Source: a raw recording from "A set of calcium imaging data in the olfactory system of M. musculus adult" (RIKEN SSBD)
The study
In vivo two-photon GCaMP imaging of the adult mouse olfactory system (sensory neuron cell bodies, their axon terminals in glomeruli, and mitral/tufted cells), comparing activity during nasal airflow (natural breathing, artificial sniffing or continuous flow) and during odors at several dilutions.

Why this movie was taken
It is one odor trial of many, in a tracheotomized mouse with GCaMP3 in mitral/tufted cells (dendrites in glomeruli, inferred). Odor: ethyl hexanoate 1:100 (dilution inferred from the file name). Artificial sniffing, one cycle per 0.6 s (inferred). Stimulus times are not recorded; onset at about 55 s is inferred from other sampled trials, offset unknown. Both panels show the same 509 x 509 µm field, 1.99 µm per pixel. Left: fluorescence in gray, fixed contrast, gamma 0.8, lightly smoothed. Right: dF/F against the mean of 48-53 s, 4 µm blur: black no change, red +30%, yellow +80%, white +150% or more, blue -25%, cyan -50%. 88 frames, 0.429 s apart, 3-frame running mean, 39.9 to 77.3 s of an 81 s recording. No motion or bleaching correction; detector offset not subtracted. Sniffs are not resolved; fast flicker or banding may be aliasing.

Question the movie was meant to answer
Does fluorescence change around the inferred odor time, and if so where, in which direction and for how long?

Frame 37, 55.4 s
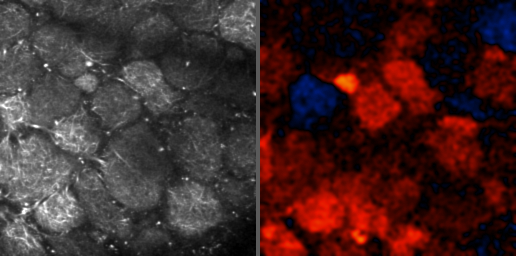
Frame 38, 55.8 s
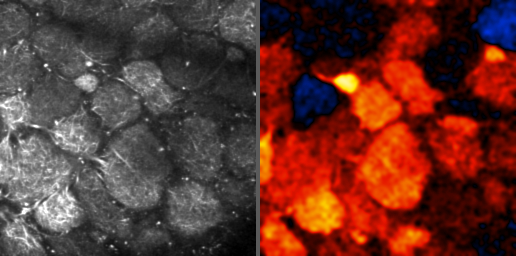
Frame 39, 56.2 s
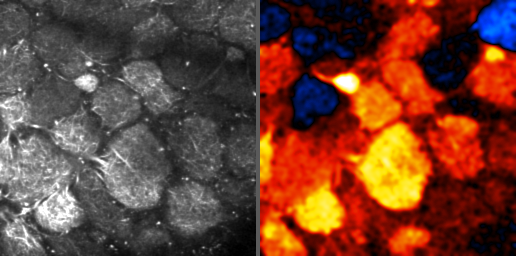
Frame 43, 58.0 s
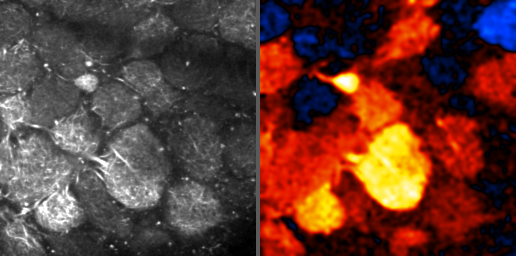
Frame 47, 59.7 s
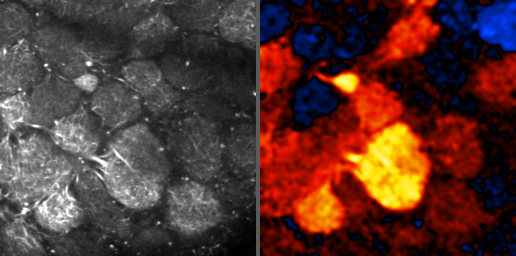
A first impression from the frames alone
A glomerulus that fully adapted during odor shows the deepest undershoot at offset, so its baseline may hide a balance of drive and suppression. Frames: the pair rises to about 40%, is near baseline by 58 s and stays there about 9 s. It then drops abruptly to about -10% at 67.4 s and nearly -30% at 68.3 s, recovering by 70.4 s. It goes negative while the central glomerulus is still near 50%. Inference: a tuft that had simply dropped out of the response should not react to odor removal. A near-zero signal could instead be excitation cancelled by inhibition or by depressed airflow-driven release, which is exposed when the ester leaves. If so, peak or late-odor dF/F maps would miss engaged glomeruli. Post-odor suppression of mitral/tufted cells is known in general; what stands out is the pairing with complete adaptation.

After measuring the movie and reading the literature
Seemingly silent glomeruli dip when the smell ends
In a mouse smelling ethyl hexanoate, a pair of glomeruli lit up, returned to rest within about four seconds although the smell seemingly continued, and then dipped by about a quarter for two to three seconds when it apparently ended; this repeated in three of three trials of one field, but the movies cannot say whether hidden excitation and inhibition had been cancelling or a fresh inhibition arrived at the end.

A pair of adjoining glomeruli that responds to ethyl hexanoate only briefly nevertheless reacts strongly when the response ends elsewhere. This is seen in 3 of 3 trials of one field. In the main movie the pair rises to about +43%, is below 10% by 58 s and averages 0-2% from 60 to 66.9 s. It drops to -29% at 68.3 s and is back by 70.4 s. The other trials give -28% and -29% at the same frame, 10 to 13 SDs below the late-odor level. The gray panel agrees. Drift is under 0.4 pixel, other glomeruli brighten at that moment, and the running mean cannot make an undershoot. Odor times are inferred.

What is not tested is the cause. There is no clean-air valve switch, no change of odor duration and no image of the input.

The first reader inferred that the flat period hides excitation cancelled by suppression. In favour, the onset and offset transients are roughly mirror images (about +0.5 and -0.45, tau near 1.3 s in exponential fits), as a change detector would give, though another model gives unequal time constants. All 3 of 17 glomeruli that adapt almost completely dip below -10% in the gray trial mean. Against, so do 8 of 14 that do not, and one neighbour still at +48% late in the odor then stays near -20%. Adaptation correlates with dip depth (rho -0.57, p 0.016), but not significantly once the pair and the corner glomerulus are left out (rho -0.43, p 0.11). It is not a rule on this evidence.

The slow beat left by the 0.6 s sniff cycle gives one further test. In late odor the pair's beat is 1.06 to 1.15 times its resting size with almost no phase shift, in every trial, while the neighbour's doubles and shifts by about 70 degrees. This shows no extra drive being cancelled, though the beat is aliased and a tonic balance could escape it. Meanwhile four measured neighbouring regions rise as the pair falls. They, or interneurons active with them, could inhibit the pair afresh.

I favour adaptation with an opposing process that outlasts the odor (about 50%), with fresh offset inhibition close behind (about 38%). The nearest paper opened is PMC8474650: mitral/tufted glomeruli adapt, and a minority show on/off and off dynamics. Decrement signalling is also known (PMC6397952). Only the pairing of complete adaptation with an offset dip was not found, and the source paper could not be opened. This is a clean, repeatable case of a known kind.

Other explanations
1. Offset-evoked lateral inhibition with no hidden balance during odor: about 38%. For: 4 of 4 measured riser regions (supp, Rdark, topL, TRsupp) rise at 67.4-67.8 s, as the pair starts to fall. In late odor the pair's aliased sniff ripple is nearly as at rest: 1.06 to 1.15 times, phase change -2 to -9 degrees in 3/3 trials, both lobes; the corner is 1.00 to 1.16 times. The same measure finds change in 'nbr' (1.9 to 2.4 times, -67 to -78 degrees) and the centre. So there is no positive sign of extra drive being cancelled. Against: topL and Rdark remain raised at 70.4 s, when the pair has recovered; a tonic balance could leave the aliased, smoothed ripple unchanged.
2. Valve or airflow transient unrelated to odor: about 9%. For: no clean-air control, and 11 of 17 glomeruli dip together. Against: TRsupp, with the strongest resting ripple, rises; resting ripple does not significantly predict the dip, though the sign is in this rival's favour (rho -0.32, p 0.14).
3. Imaging or processing artefact: about 2%. Against: both panels, glomerular borders, 3/3 trials, sub-pixel drift, no boxcar undershoot.
4. Sensor kinetics alone: about 1%; decay cannot by itself carry the signal below rest (established knowledge).

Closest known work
Nearest: PMC8474650 (Storace & Cohen 2021; passages read). Two-photon mitral/tufted glomeruli; 62 of 500 measurements had complex dynamics (on/off, off, off then suppression, polarity change) not seen in input, and the title result is that the bulb adds to adaptation. Same: adaptation and offset dynamics in output glomeruli. Differs: the passages read do not pair complete adaptation within one odor presentation with an offset dip. What is left as new is only that pairing, in three trials of one field.
PMC6397952 (Parabucki et al. 2019; passages read): spikes of a subset of mitral/tufted cells signal concentration increments or decrements, proposed to arise from history-dependent adaptation. Same: change detection. Differs: 2-fold steps over a few sniffs, not removal after 12 s.
PMC8059884 (Moran et al. 2021; passages read): adapting and suppressive glutamate signals match mitral/tufted calcium. Same: candidate mechanism. Differs: no offset undershoot in the passages read.
PMC3578271 (passages read): juxtaglomerular OFF cells that follow stimulus duration; relevant to rival 1. Differs: cell bodies, activation.
PMC4672005 (passages read): mitral/tufted adaptation resembles a 3- to 10-fold lower concentration. Differs: no offset.
PMC8369031 (review, passages read): adaptation mechanisms including inhibition.
PMC4585128 (abstract opening only): habituation after 30 s odor attributed to reduced input.

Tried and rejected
Global dimming, motion, duplicate frames, saturation and boxcar undershoot: rejected. Global airflow pause: not supported, since TRsupp and others rise. Dip set by resting ripple: not significant (rho -0.32, p 0.14). Dip set by peak size: weak (-0.31). Dip set by adaptation: significant in the full set but not without the pair and corner, so not claimed as a rule. Excess sniff ripple in the pair in late odor: at most 15% more, no phase shift. Equal on and off time constants: hold in exponential fits, not in the step model. First k-means map used only to place ROIs; its colour decoding was then refined.

